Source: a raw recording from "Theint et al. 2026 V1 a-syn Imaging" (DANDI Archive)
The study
The authors inject primary visual cortex (V1) of Thy1-jRGECO1a mice with alpha-synuclein pre-formed fibrils, which seed aggregates in neurons, or with a control solution, and image the awake mice through a cranial window over the following months. They ask how cortical alpha-synuclein pathology affects spontaneous and visually evoked activity.

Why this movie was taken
It is one of many recordings, made 5 months after injection in upper layers of V1 during drifting gratings. The file does not say whether this mouse received fibrils or control. Two-photon imaging shows jRGECO1a, a red calcium indicator that brightens in neurons and their processes when they fire; aggregates are not reported. Left: fluorescence. Right: the same field as rise above baseline (each pixel's 30th percentile in the clip), 0% black to +74% white; faint flickering grain is photon noise. Pixels 1.1 µm, each panel about 410 µm wide. The clip is a 59.6 s excerpt, 150 frames, 0.4 s apart, each averaging 4 raw frames. Frames were rigidly aligned; motion in depth remains and bleaching is uncorrected. By protocol, gratings in one of 8 directions were shown for 1 s with 3 s of gray between; onsets and directions are not in the file.

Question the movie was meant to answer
Which cells or processes change in calcium signal during grating presentation, when, and how often?

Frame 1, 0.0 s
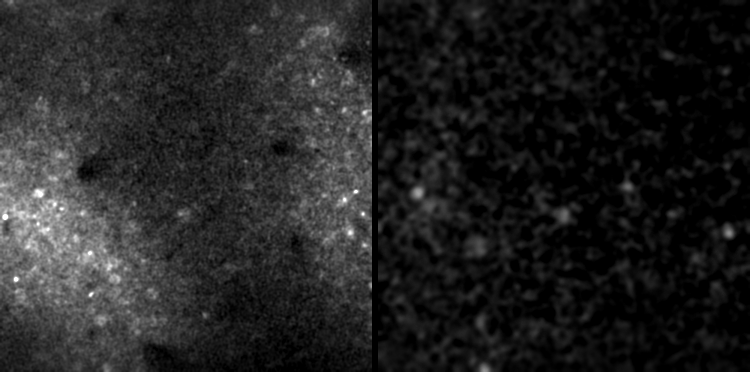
This is upper-layer primary visual cortex in an awake mouse, where excitatory neurons receive visual input relayed through thalamus and other cortical layers. Many V1 neurons prefer a particular orientation or direction, so each grating should recruit only a subset. Spikes open voltage-gated calcium channels; calcium binds jRGECO1a, which brightens quickly and, in V1 of Thy1-jRGECO1a mice, halves within about 0.11–0.18 s after a grating response (PMC6181368). A 0.4 s frame can therefore catch a transient but not single spikes, and a site bright for several frames has probably kept firing. The study asks whether alpha-synuclein aggregates alter this activity, but this mouse's treatment is unknown and aggregates are not visible.

Faint, ring-like cell bodies and small puncta lie in hazy neuropil, the mesh of dendrites and axons. The dark holes are probably blood vessels, and the dim central band may be shadowed by a vessel above. Some steady bright puncta are probably indicator trapped in lysosomes, where it responds little to calcium (PMC4846379), rather than active processes.

Activity is sparse now: most of the tissue sits near baseline, while a handful of compact sites are modestly raised, including one in the bright left neuropil, one near the right edge and a dimmer, soma-like one near the centre. These are probably individual neurons or processes firing. One frame cannot tell whether a grating is on.

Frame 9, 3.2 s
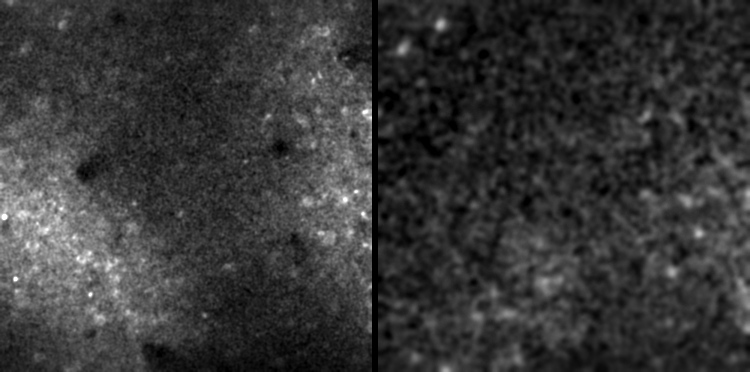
Different small sets of V1 neurons fire in turn rather than the whole population firing together. The soma-like site near the centre peaks at 0.8 s and stays raised until 1.2 s, probably through repeated spiking since a single transient would largely have faded, and is weak by 2.0 s. The sites in the left neuropil and near the right edge fade earlier.

A compact cell body beside the right-hand vessel fires twice: it is bright at 0.8 s, nearly dark at the field-wide low of 1.2 s, and brighter still at 1.6 and 2.0 s. A cell well above it joins the second burst at 1.6 s, and another above the left neuropil at 2.0 s; all three are near baseline by 2.8 s. Such rises and decays fit brief spike bursts. Shared tuning or input could explain the paired onset, but without grating times it could equally be spontaneous.

At 2.8 s the steady puncta lose about a fifth of their contrast everywhere, so the tissue moves briefly in depth. By 3.2 s they are sharp again, two upper-left sites are active, and the hazy tissue is about 10% brighter, most in the lower right. Because focus is normal then, this is probably calcium in many fine processes.

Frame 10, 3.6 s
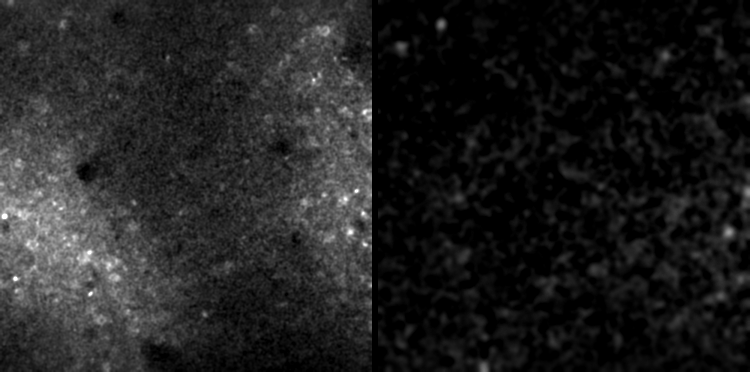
The diffuse neuropil signal collapses within 0.4 s while two upper-left neurons or processes keep an elevated calcium signal, so their activity is separable from whatever raised the wider field. One is only slightly dimmer than at 3.2 s and the other has faded more, which fits calcium clearing after a burst, perhaps with a few further spikes in the brighter one.

The haze falls by about 10%, but the steady puncta keep their contrast. A depth shift would have blurred them and a loss of brightness would have dimmed them, so neuropil calcium probably fell as shared input ended. The drop is fast but within reach of this indicator, which halves in under 0.2 s in these mice (PMC6181368).

The compact sites on the right also swap: those active at 3.2 s are gone, and the right-edge site that was raised at 0.0–0.4 s is bright again. Almost nothing is visible there between its two episodes, so it is a neuron firing again rather than a steady punctum moving into focus.

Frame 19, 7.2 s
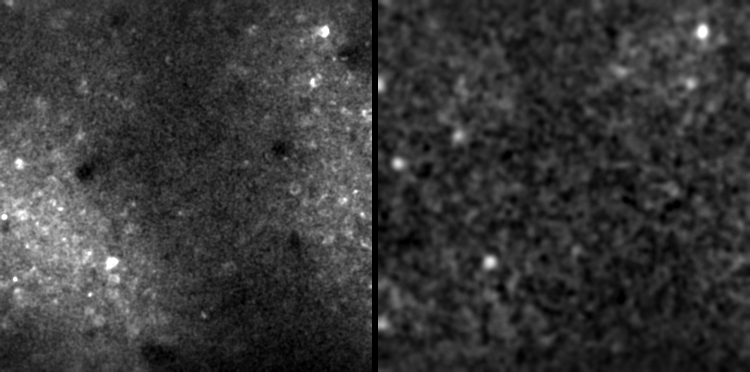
After a quiet moment at 4.0 s, when little but the right-edge neuron stays raised, V1 neurons resume firing in sparse, changing groups. The right-edge neuron keeps its signal from 3.6 to 4.4 s, probably through continued spiking, then drops. By 4.8 s one upper-right cell and the cell beside the right-hand vessel brighten strongly. The upper-right cell is low by 5.2 s, recovers at 6.4 s and is bright again at 6.8–7.2 s, so it probably fires at least two bursts. A lower-right cell has its own transient, bright at 5.6 and 6.0 s and fading at 6.4 s.

The upper-left neuropil rises diffusely at 5.6 s, then declines over about 0.8 s while a compact site within it stays active. This local, gradual decay fits shared input to many fine processes.

At 7.2 s two cells in the left neuropil join, far brighter than their surroundings and probably bursting. The field-wide haze also rises by about 10% while the steady puncta keep their contrast, so it probably reports calcium in many fine processes rather than movement in depth. The renewed recruitment could be grating-driven or spontaneous.

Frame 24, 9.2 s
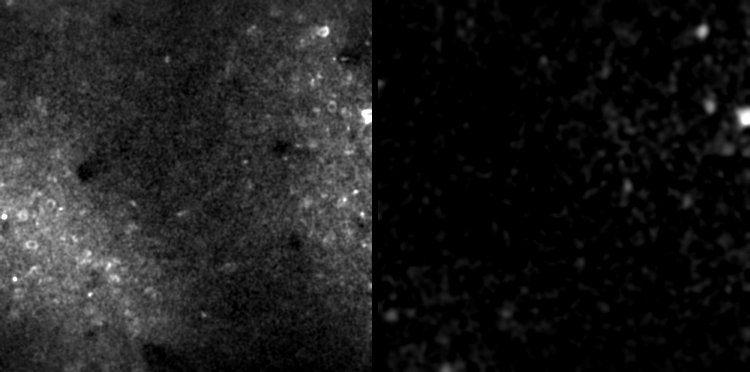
V1 neurons keep firing in brief, changing groups, and one repeats at a telling interval. The right-edge neuron, on the lower part of that edge, switches on again at 7.6 s, exactly 4.0 s after its onset at 3.6 s, and stays bright until 8.4 s. A response of about 1.2 s every 4 s is what a 1 s grating in a 4 s cycle would produce, though two onsets are not proof. A weaker cell below it is raised at 8.0–8.4 s.

Other cells follow their own timing. The upper-right cell and the two left neuropil cells lose most of their signal by 7.6 s, as this fast indicator allows after a burst. The upper-right cell brightens strongly again at 8.8 s and is fading by 9.2 s, which fits another burst.

At 8.4 s more sites join, including a pair above the left neuropil and a pair beside the right-hand vessel, but the small steady puncta blur as the whole field rises, so a depth shift contributes there.

By 9.2 s focus has returned and the field falls to a low. A different right-edge neuron, higher up, becomes the brightest site, most likely through a strong burst.

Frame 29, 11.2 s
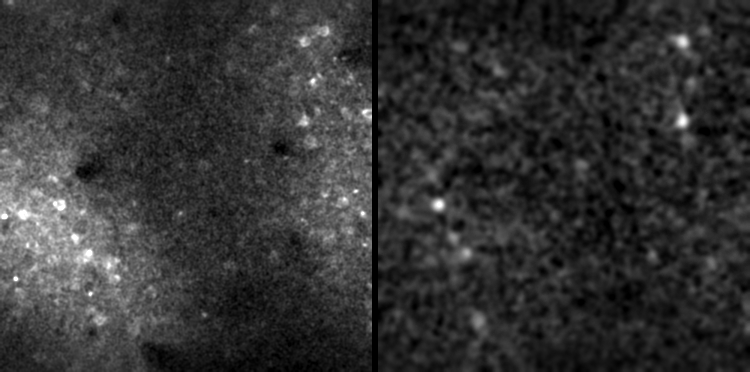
V1 neurons pass through a quiet spell, then a new, wider group starts firing. The upper right-edge neuron loses most of its calcium signal by 10.0 s, then brightens strongly again at 10.8 s and is fading by 11.2 s, so it probably fires two separate bursts. The upper-right cell stays bright through 9.6 s and is near baseline by 10.4 s.

Recruitment is staggered: a cell just below the upper-right cell rises from 10.4 s, peaks at 10.8 s and then weakens. A left neuropil cell starts at 10.8 s and is brighter at 11.2 s, probably through continued spiking. By then others below it have joined, as have the upper-right cell's neighbour and a cell above the right-hand vessel.

The surrounding tissue also rises by about 10% over 0.8 s while steady puncta across the field stay sharp, which fits shared input to fine processes better than a depth shift. Ring-like somata on the left stand out less than at 9.2 s, as they would when the neuropil around them brightens. The lower right-edge neuron that was on at 3.6 and 7.6 s is silent, so this recruitment probably belongs to the gray interval between gratings.

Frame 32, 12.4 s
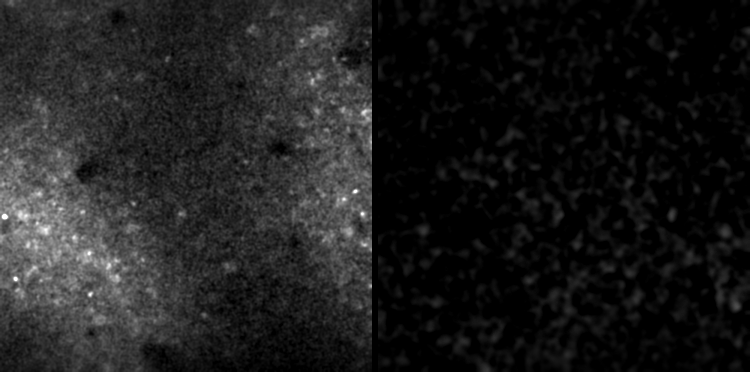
The V1 group active at 11.2 s stops firing just as the probable grating response returns, and the field then goes quiet. The lower right-edge neuron and a cell below it brighten at 11.6 s. For the former this is the third onset spaced by 4.0 s, after 3.6 and 7.6 s, and again it fades within about 1.2 s. That match to the protocol strongly suggests it is driven by the gratings, even though their times are not recorded.

The upper-right neighbour and the cell above the right-hand vessel are near baseline by 11.6 s, which fits brief bursts. The bright left neuropil cell fades over about 0.8 s, while one below it stays raised at 11.6 s, probably through later spikes. An upper-left cell brightens at 11.6 s, then two weaker sites in and above the left neuropil at 12.0 s. By 12.4 s almost none stands out.

The surrounding tissue dims stepwise while steady puncta stay sharp, which fits falling neuropil calcium. The broad rises at 3.2, 7.2 and 11.2 s each peak just before that neuron's onset, in late gray, so the gratings may curb this diffuse activity rather than cause it.

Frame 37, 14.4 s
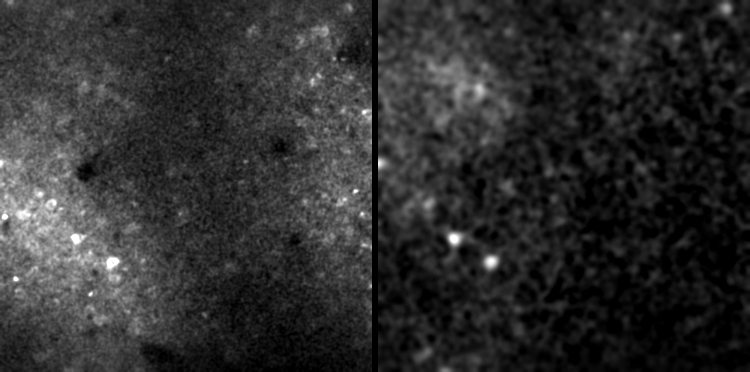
V1 leaves its quiet spell through staggered firing of single cells, then a stronger, regional recruitment begins. A ring-like upper-right cell, probably the one that burst earlier, brightens by 12.8 s and fades over about 0.8 s. An upper-left cell rises sharply at 13.6 s alongside weaker sites near the centre and left. Most have lost much of their signal by 14.0 s, which fits brief bursts.

At 14.4 s two left neuropil somata become the brightest sites within one frame, probably bursting together through shared input or tuning. The upper-left tissue rises diffusely around a compact site while much of the right stays low, so calcium is probably increasing in local dendrites and axons. Steady puncta keep their contrast, so movement in depth does not explain it.

The lower right-edge neuron that marks the probable gratings is silent throughout. This recruitment therefore most likely arises in the gray interval, about 2 s after the last grating ended, from spontaneous or internally driven activity rather than a direct grating response.

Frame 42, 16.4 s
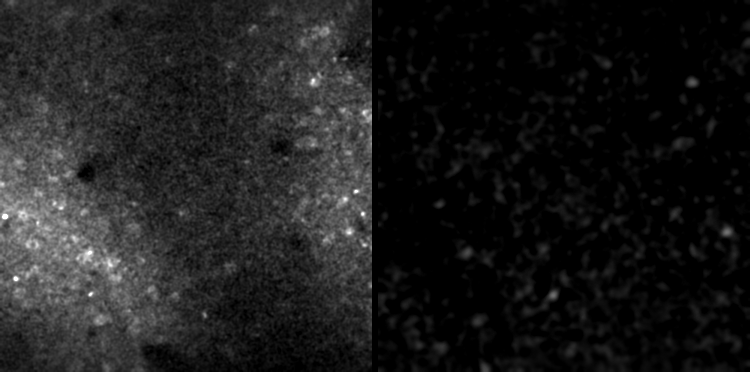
The V1 group recruited at 14.4 s spreads, then shuts down as the next probable grating begins. The two left neuropil somata part ways: the upper one falls to about half by 14.8 s and is near baseline by 15.6 s, while its partner stays strong through 15.6 s and fades at 16.0 s. The partner probably kept spiking after a shared onset; focus there stays nearly normal.

Recruitment passes between cells. A cell on the right is brightest at 14.8 s; at 15.2 s the upper right-edge neuron flares strongly and another left neuropil cell peaks. Both have largely faded by 15.6 s, when the lower right-edge neuron switches on, 4.0 s after its 11.6 s onset, and stays raised at 16.0 and 16.4 s. The cell beside the right-hand vessel is weakly raised at 15.6 s, followed at 16.0 s by an upper-right one.

The upper-left neuropil spreads its rise at 14.8 s, then dims over about 1.2 s while the haze falls across the field, consistent with calcium clearing from fine processes as shared input wanes. The near-silence at 16.4 s comes 4 s after the 12.4 s lull, and both fall at the end of the right-edge neuron's response, so these lulls probably follow the gratings.

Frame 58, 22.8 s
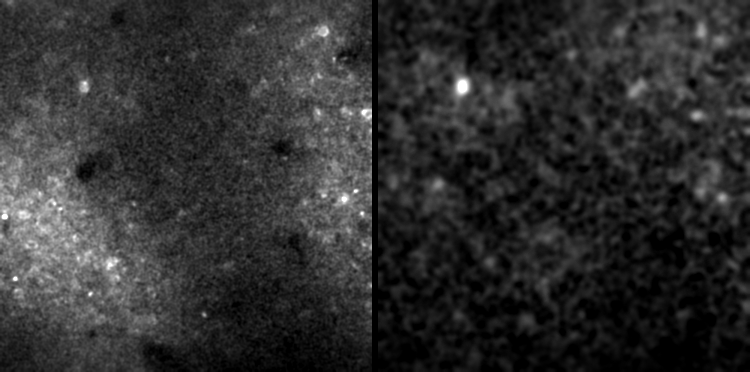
V1 alternates between two kinds of activity: brief responses locked to the probable gratings and scattered bursts in the gray between them. At 16.8 s the haze falls to about 10% below its usual level while steady puncta keep their contrast, so neuropil calcium is probably low just after the grating. By 17.6 s two upper-right cells and one above the right-hand vessel are bright. At 18.4 s one of the upper-right pair remains strong while its partner has dimmed, and a local cluster above the vessel and two cells nearer the centre stand out; slight blurring of puncta then may add to the spread.

By 19.6 s calcium is near baseline almost everywhere, but the lower right-edge neuron switches on, again 4.0 s after its last onset, and stays strong to 20.4 s. A cell below it joins at 20.0–20.4 s, as it did at 8.0–8.4 s but not in every cycle, which fits direction tuning. The haze falls again at 20.8 s.

A left neuropil cell fires at 21.2 s, the upper tissue rises diffusely from 21.6 s, and by 22.8 s an upper-left neuron is by far the strongest responder, probably bursting. Puncta stay sharp at 22.8 s, so this gray-period rise is probably calcium rather than movement in depth.

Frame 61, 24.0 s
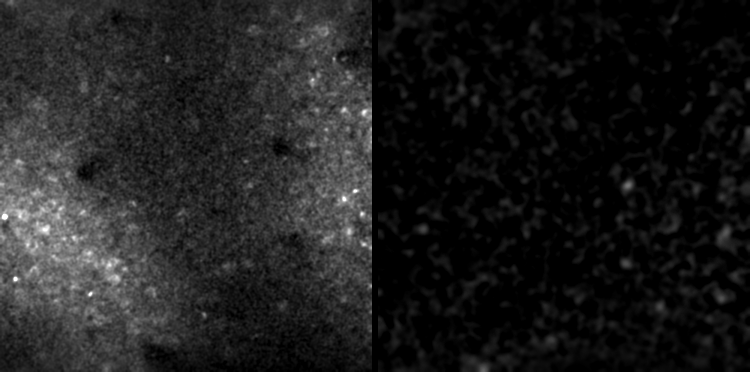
The V1 group recruited around 22.8 s stops firing in stages as the probable grating response returns, and the field goes back to near-silence. The upper-left neuron stays strong at 23.2 s, probably through further spikes, then loses most of its calcium signal by 23.6 s and is near baseline at 24.0 s. Its dim cell body remains visible there, so the fall is mostly calcium clearing rather than the cell leaving the focal plane.

Recruitment is handed on at the right edge. A site there, only modestly raised at 22.8 s, flares at 23.2 s and weakens by 23.6 s; it sits at a steady bright punctum, so it could be a bursting cell beside that punctum. At 23.6 s the lower right-edge neuron switches on, keeping its 4.0 s spacing, with weaker sites below it. A left neuropil site is weakly raised over the same two frames.

The even, field-wide haze at 23.2 s drops by about 10% by 24.0 s while puncta contrast hardly changes, so fading neuropil calcium explains it better than movement in depth. The lull at 24.0 s follows the right-edge onset, as those at 12.4, 16.4 and 20.8 s did.

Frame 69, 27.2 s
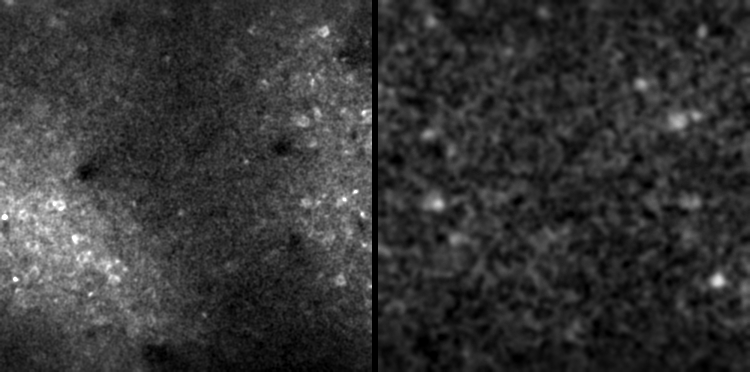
V1 passes through its deepest lull so far just after a probable grating, then recruits a new, scattered group one cell at a time. At 24.8–25.2 s almost no neuron is raised and the haze lies about 10% below its usual level, yet steady puncta keep their contrast and ring-like somata are well resolved. The cells are therefore probably in focus but not firing, and neuropil calcium has fallen too. A cell just above the right-hand vessel then flares at 25.6 s, is lost by 26.0 s, and is raised again at 26.4 and 27.2 s, which fits separate bursts.

In the left neuropil a soma brightens at 26.0 s. The site appears to shift by about one cell width at 26.8 s and is broader at 27.2 s, so two touching neurons are probably firing in overlapping bouts. The ring-like upper-right cell stays modestly raised from 26.0 s, and by 27.2 s a lower-right soma joins strongly.

The surrounding tissue rises over about 1 s, from the upper right first, while puncta keep their contrast, which fits shared input to fine processes. The rise peaks about 4 s after the one at 22.8–23.2 s and before the next response of the right-edge neuron is due, so it again belongs to late gray.

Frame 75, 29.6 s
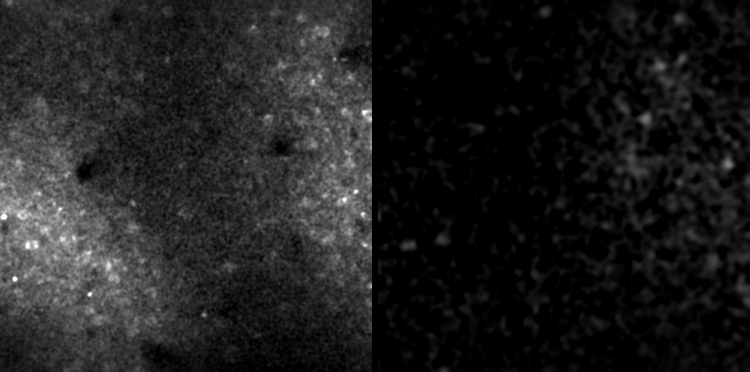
V1 neurons complete another relay of brief firing around a probable grating, then fall almost silent together. The lower right-edge neuron switches on at 27.6 s, 4.0 s after its last onset, and stays raised through 28.4 s, while the lower-right soma from 27.2 s is still raised. By 28.0 s a left neuropil soma, cells beside the right-hand vessel and a lower-central soma have joined. The lower-central soma weakens at 28.4 s and is strong again at 28.8 s, perhaps from a second burst, while a soma nearer the centre peaks between them. Their responses show that the dim central band contains active neurons.

A second group is clear at 28.8 s: a cell above the right-hand vessel, near the one active at 27.2 s, and a lower-left soma. Another right-edge neuron flares only at 29.2 s. The steady puncta lose about a quarter of their contrast at 28.8 s and are still blurred at 29.2 s, so some of these cells may partly have moved into focus. The cell above the vessel is still raised once focus returns at 29.6 s, so it probably did fire.

At 29.6 s the left somata and puncta are sharp yet near baseline, which suggests true quiet; the right tissue remains weakly raised.

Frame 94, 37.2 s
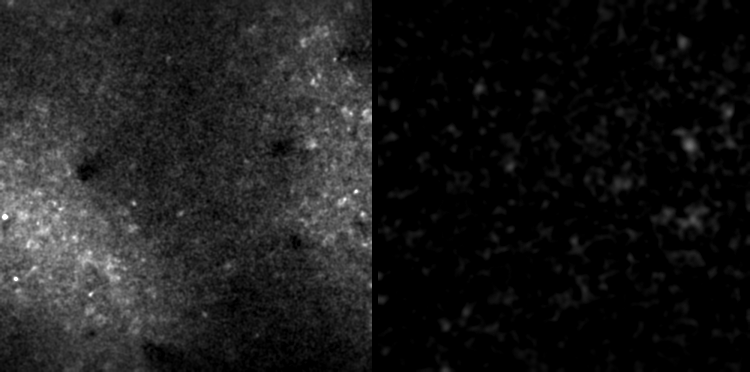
V1 keeps recruiting a few neurons at a time between probable gratings and falls almost silent after them. At 30.8 s an upper-right cell and a left neuropil cell are strongly raised, probably by spike bursts. The lower right-edge neuron switches on at 31.6 s and stays strong to 32.4 s, as the other two go quiet, keeping its 4.0 s spacing.

The ring-like upper-right cell fires at 32.8 s, dips, and is strong again at 34.4–34.8 s, which fits repeated spiking. A lower-left soma and a lower-right edge site are bright at 33.6 s, and by 34.8 s a cell above the right-hand vessel joins. The right-edge neuron returns on schedule at 35.6 s, more weakly than before.

The tissue rises broadly at 33.2–33.6 s, partly settles by 34.8 s with a patch still raised at upper right, and is low at 36.8–37.2 s. Puncta keep their contrast throughout, so shared input to fine processes is likelier than movement in depth, and the low probably reports reduced neuropil calcium after the grating.

No other compact cell stands out clearly at 36.0 s. At 37.2 s the soma beside the right-hand vessel and a small cluster below it are weakly raised.

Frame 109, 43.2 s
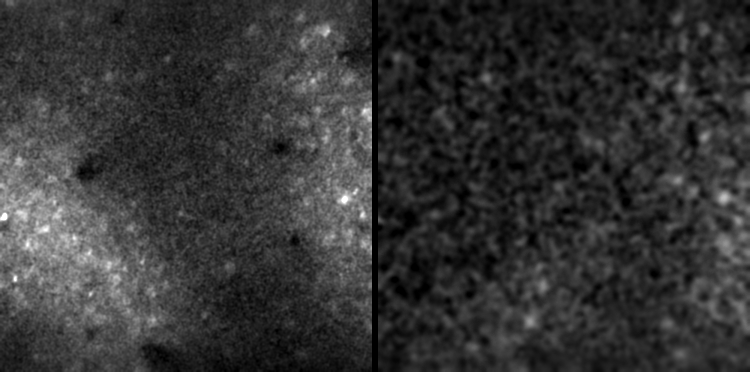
V1 neurons fire in a sparse relay, give one clear response to a probable grating, fall quiet, then show a broader but ambiguous rise. The soma beside the right-hand vessel peaks at 38.0 s and is fading at 38.4 s, when two neighbouring sites at the inner edge of the left neuropil join it, probably through brief bursts. By 39.2 s all three have faded, and the upper right-edge neuron flares far above its surroundings.

The lower right-edge neuron switches on at 39.6 s, again on the 4 s rhythm, and the cell below it joins at 40.0–40.4 s. That cell also fired at 8.0 s, 32 s earlier, as a neuron tuned to one of eight directions would if the order repeats, but that is a guess. At 40.8 s the haze drops to about 11% below its usual level with puncta still sharp, the deepest post-grating lull so far. Two adjacent right-side sites are active at 41.2 s while the nearby tissue stays dark, so their firing is local.

The tissue rises at 41.6 s, and little stands out at 42.4 s except a weak lower-central site. At 43.2 s the tissue rises again, most on the right, but steady puncta lose contrast everywhere, so movement in depth inflates this rise.

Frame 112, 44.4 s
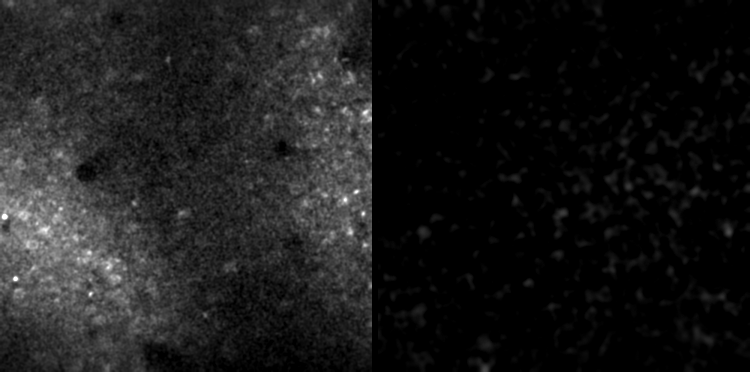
V1 neurons fire one more brief, scattered relay and then go almost silent. At 43.6 s a lower-right soma flares strongly, while an upper-left soma also brightens. The weaker neighbour above that lower-right soma is the right-edge neuron, switching on at its expected time, 4.0 s after 39.6 s, but with one of its smallest signals, perhaps because the tissue is out of focus or the grating direction suits it less. The lower-right soma is dimmer at 44.0 s and near baseline at 44.4 s, as expected when calcium clears after a short spike burst. By 44.0 s activity has passed to weaker sites around the right-hand vessel, in the left neuropil and at the lower-left edge. Only faint traces remain at 44.4 s.

The right-edge punctum bright at 43.2 s drops within one frame as the broad rise shrinks, first on the left and upper side. Puncta are most blurred at 43.6 s and sharp again by 44.4 s, so movement in depth distorts this exchange. Because several somata are then well resolved yet not raised, this lull is probably real quiet. It begins within the right-edge neuron's response window, like earlier lulls near the end of a probable grating.

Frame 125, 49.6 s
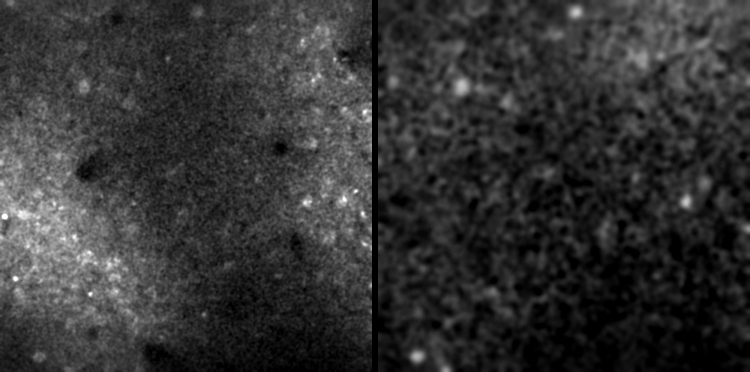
V1 falls to the deepest lull so far, then a scattered group fires strongly together before activity passes to other cells. At 44.8–45.2 s nearly no neuron is raised and the haze lies about 16–17% below its usual level, while steady puncta keep most or all of their contrast. Neuropil calcium is therefore probably low just after the grating, rather than the recording losing brightness or focus. The cell beside the right-hand vessel flares first, at 45.6 s. By 46.0 s an upper-left soma, an upper-right soma, one at the inner edge of the left neuropil and one within it are strongly raised. They are far apart and fire about 1–2 s after the grating should have ended, so a rebound, shared arousal or spontaneous input is likelier than a direct grating response. By 47.2 s most of their calcium has cleared.

A different upper-left soma is active at 47.2 s. At 47.6 s the right-edge neuron switches on again on schedule, with the cell beside the right-hand vessel, and a left neuropil cell joins at 48.0 s and peaks at 48.4 s. A lower-left soma persists from 48.8 to 49.6 s, when the upper-left soma from 46.0 s also returns, more weakly. The accompanying broad rise is strongest at upper right, where puncta stay sharp, so it probably reports neuropil calcium.

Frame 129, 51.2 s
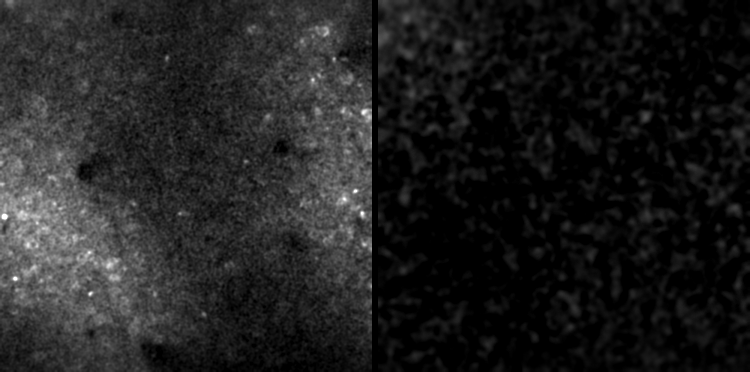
V1 neurons shut down in stages, one cell fires a late isolated burst, and the field falls almost silent. By 50.0 s the upper-left and top somata and the right-side cell have lost most of their calcium signal. The lower-left soma stays bright and then fades over about 0.8 s, suggesting it fired longer or later. A left neuropil cell is briefly raised at 50.0 s.

A cell just above the right-hand vessel starts to brighten at 50.4 s, flares at 50.8 s and is near baseline at 51.2 s. Its neighbours stay dark, which favours its own spike burst. Loss within one frame needs no focus change, since this indicator halves in under 0.2 s in these mice (PMC6181368).

The upper-right diffuse rise drops sharply by 50.0 s while steady puncta there keep their contrast, so neuropil calcium probably falls. At 51.2 s puncta and an upper-right ring-like soma are sharp, so the quiet is probably real. It is a shallow lull in late gray, before the next response of the right-edge neuron is due, so not every lull follows a grating.

